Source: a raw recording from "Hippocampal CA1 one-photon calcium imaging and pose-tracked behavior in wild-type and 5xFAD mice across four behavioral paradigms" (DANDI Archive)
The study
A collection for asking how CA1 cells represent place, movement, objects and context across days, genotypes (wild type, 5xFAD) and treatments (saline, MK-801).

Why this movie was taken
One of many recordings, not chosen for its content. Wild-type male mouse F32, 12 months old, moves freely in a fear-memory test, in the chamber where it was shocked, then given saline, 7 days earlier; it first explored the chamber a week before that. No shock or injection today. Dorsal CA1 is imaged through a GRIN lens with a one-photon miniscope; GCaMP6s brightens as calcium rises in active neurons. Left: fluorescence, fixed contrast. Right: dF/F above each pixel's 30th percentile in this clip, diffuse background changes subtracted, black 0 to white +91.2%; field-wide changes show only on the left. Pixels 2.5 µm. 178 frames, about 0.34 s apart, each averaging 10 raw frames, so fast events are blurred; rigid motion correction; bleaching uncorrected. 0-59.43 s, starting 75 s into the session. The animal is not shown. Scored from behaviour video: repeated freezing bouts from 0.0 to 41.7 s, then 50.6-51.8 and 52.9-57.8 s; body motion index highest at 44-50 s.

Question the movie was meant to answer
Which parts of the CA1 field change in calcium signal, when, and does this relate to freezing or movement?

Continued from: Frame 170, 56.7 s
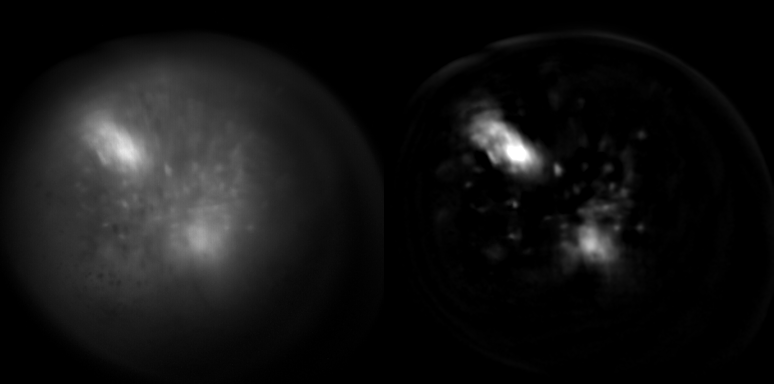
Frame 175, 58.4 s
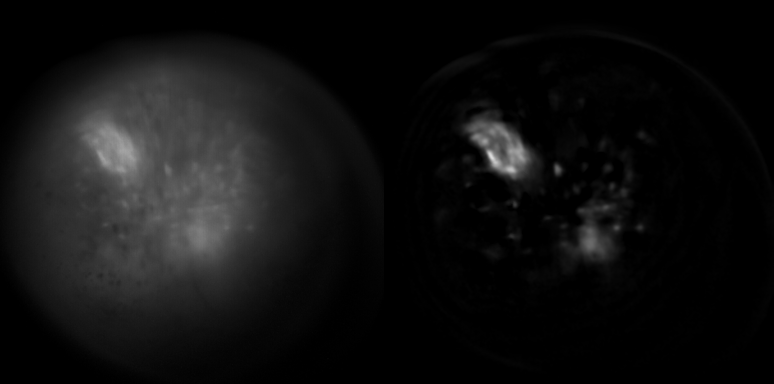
The new event in the outer larger cluster passes its peak and starts to clear, with its core still in place. The core shrinks from 57.1 s and falls below the display limit by about 57.8 s. Raw fluorescence dims too, so net calcium removal probably now exceeds entry. The haze ahead of it retreats and no new tissue ignites toward the gap. One narrow, elongated element on the flank away from the bright isolated cell rises until about 58.1 s while the interior fades. Cells or processes within the patch therefore peak at different times, and late local recruitment continues. The remaining streaks favour several elements over one diffuse source. A peak that ignites and clears in place is weak evidence for a sustained travelling wave here.

The second wave keeps fading in place, with no new surge. The isolated cell between the events stays active. Both declines begin before freezing ends at 57.8 s and continue across it, so the end of freezing did not start them.

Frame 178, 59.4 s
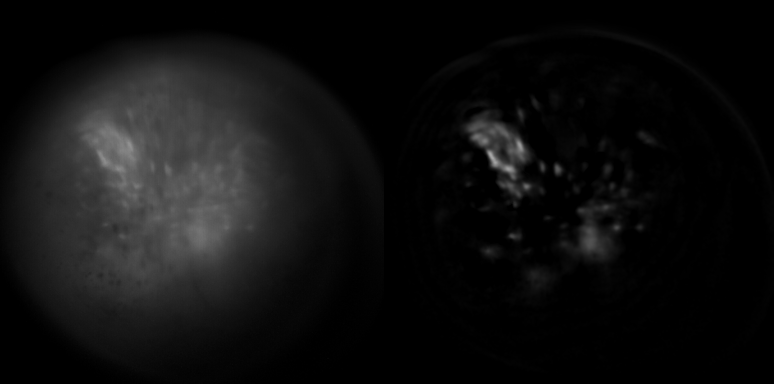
The event in the outer larger cluster of CA1 recruits fresh cells beyond its inner end while its core keeps clearing calcium, so the event is not over. Spots and short streaks appear there at 58.8 s and strengthen through 59.4 s, reaching roughly 50-70 µm past the old edge. They are probably somata or processes igniting nearly together, as at this event's onset, rather than following the older wave's slow front. Within the patch, the interior sinks while a streak on the flank facing the isolated cell rises, so its elements still peak separately.

A cell between that flank and the isolated cell also switches on, and others across the larger cluster brighten. A faint, diffuse patch emerges at the cluster's lower margin, perhaps a separate local event. Freezing ended at 57.8 s and the mouse is moving again, so movement-related input could drive these scattered rises, but a small focus shift could exaggerate them. The second wave dims further, arguing against uniform drive. Over the whole clip, local events rise and fall during both freezing and movement, with no consistent link to either. The diffuse glow of the whole field was highest around the main movement period, although its rise began before it.

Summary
CA1 cells, probably mostly pyramidal neurons, fire sparsely, and GCaMP6s reports each burst as a slowly fading calcium rise. Through the minute, individual cells in both clusters switched on and off at mostly staggered times. Much larger local calcium events were superimposed on this, and so was a diffuse brightening of the whole field.

The first event filled a patch of upper CA1 from about 18 s, after a smaller glow beside it peaked at 17 s; it peaked near 23-25 s and had mostly faded by 30 s. A second began just outward of it at 31 s and travelled as a patch or band, down through the smaller cluster and past the field's centre. Its front kept a nearly constant 20 µm/s for about 20 s and more than 400 µm, then halted at 54.7 s and faded in place. A third ignited in the outer larger cluster near 54 s, peaked around 57 s and recruited cells at its inner end by 59.4 s. Successive recruitment of cells and processes, with calcium clearing behind, best explains the second event. Its mechanism is not visible.

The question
The movie answers this partly. Where and when calcium changes is clear: scattered cells throughout, upper CA1 at 18-30 s, the travelling event from upper CA1 at 34.2 s to the smaller cluster by 45-51 s, and the outer larger cluster at 54-59.4 s.

The local events show no consistent relation to behaviour. The first ignited in a two-second pause with movement and peaked in freezing; the second began in freezing and crossed every later change of state at the same pace; the third began and peaked in freezing. The diffuse raw glow is the best candidate for a movement signal. It rose about 6% with movement at 8-10 s and stood 25-30% up, even far from the wave, at 44-50 s. In this clip and four of the five others from this dataset it tends to be higher when the mouse moves more. But its large rise began near 40 s, before the strongest movement, and scattered light from the wave adds to it. Several cells rose together near 28 s and 45 s, in a pause or at movement onset, yet single-cell turnover was similar in freezing. Cell-by-cell traces across many bouts are needed.

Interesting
1. The second event resembles hippocampal calcium microwaves reported after viral, synapsin-driven expression of indicators: 200-300 µm wide, 5-25 µm/s, neither seizure-like nor concentrically spreading (PMC11265795). Here the promoter is CAG, so the match is suggestive. I am confident that it travels, less sure that the indicator causes it. No comparable travelling event appears in a one-minute clip of this mouse from its first chamber exposure, or in those of two other wild-type mice and one 5xFAD mouse; a second 5xFAD mouse shows smaller clustered bursts. Comparing indicator doses or transgenic expression, with local field recordings, would test the cause.

2. The second event's brightness waxed and waned, with peaks near 38, 41, 46, 50-52 and 55 s, while its front advanced steadily. Speed therefore seems set by how neighbours recruit each other, and brightness by the local tissue, such as cell density, indicator level or depth relative to focus. My confidence is high for the steady front and low for the cause of the brightness changes. Two-photon imaging of many waves through the same tissue would show whether the bright places repeat.

3. The diffuse glow may be neuropil, blood flow or glia. CAG can label some astrocytes (PMC8426581), and astrocyte calcium in mouse CA1 integrates past movement over seconds (PMC11089000). Its start before the strongest movement is a difficulty for this. Neuron-only and astrocyte-only indicators, with arousal monitored, would separate these.

4. The second event did not visibly return to tissue it had left, yet much of the tissue active near 17 s joined the third event 38 s later. Recently active cells may be briefly refractory. This is tentative, from few events. Optogenetically stimulating cells before and after a wave would measure their recovery.

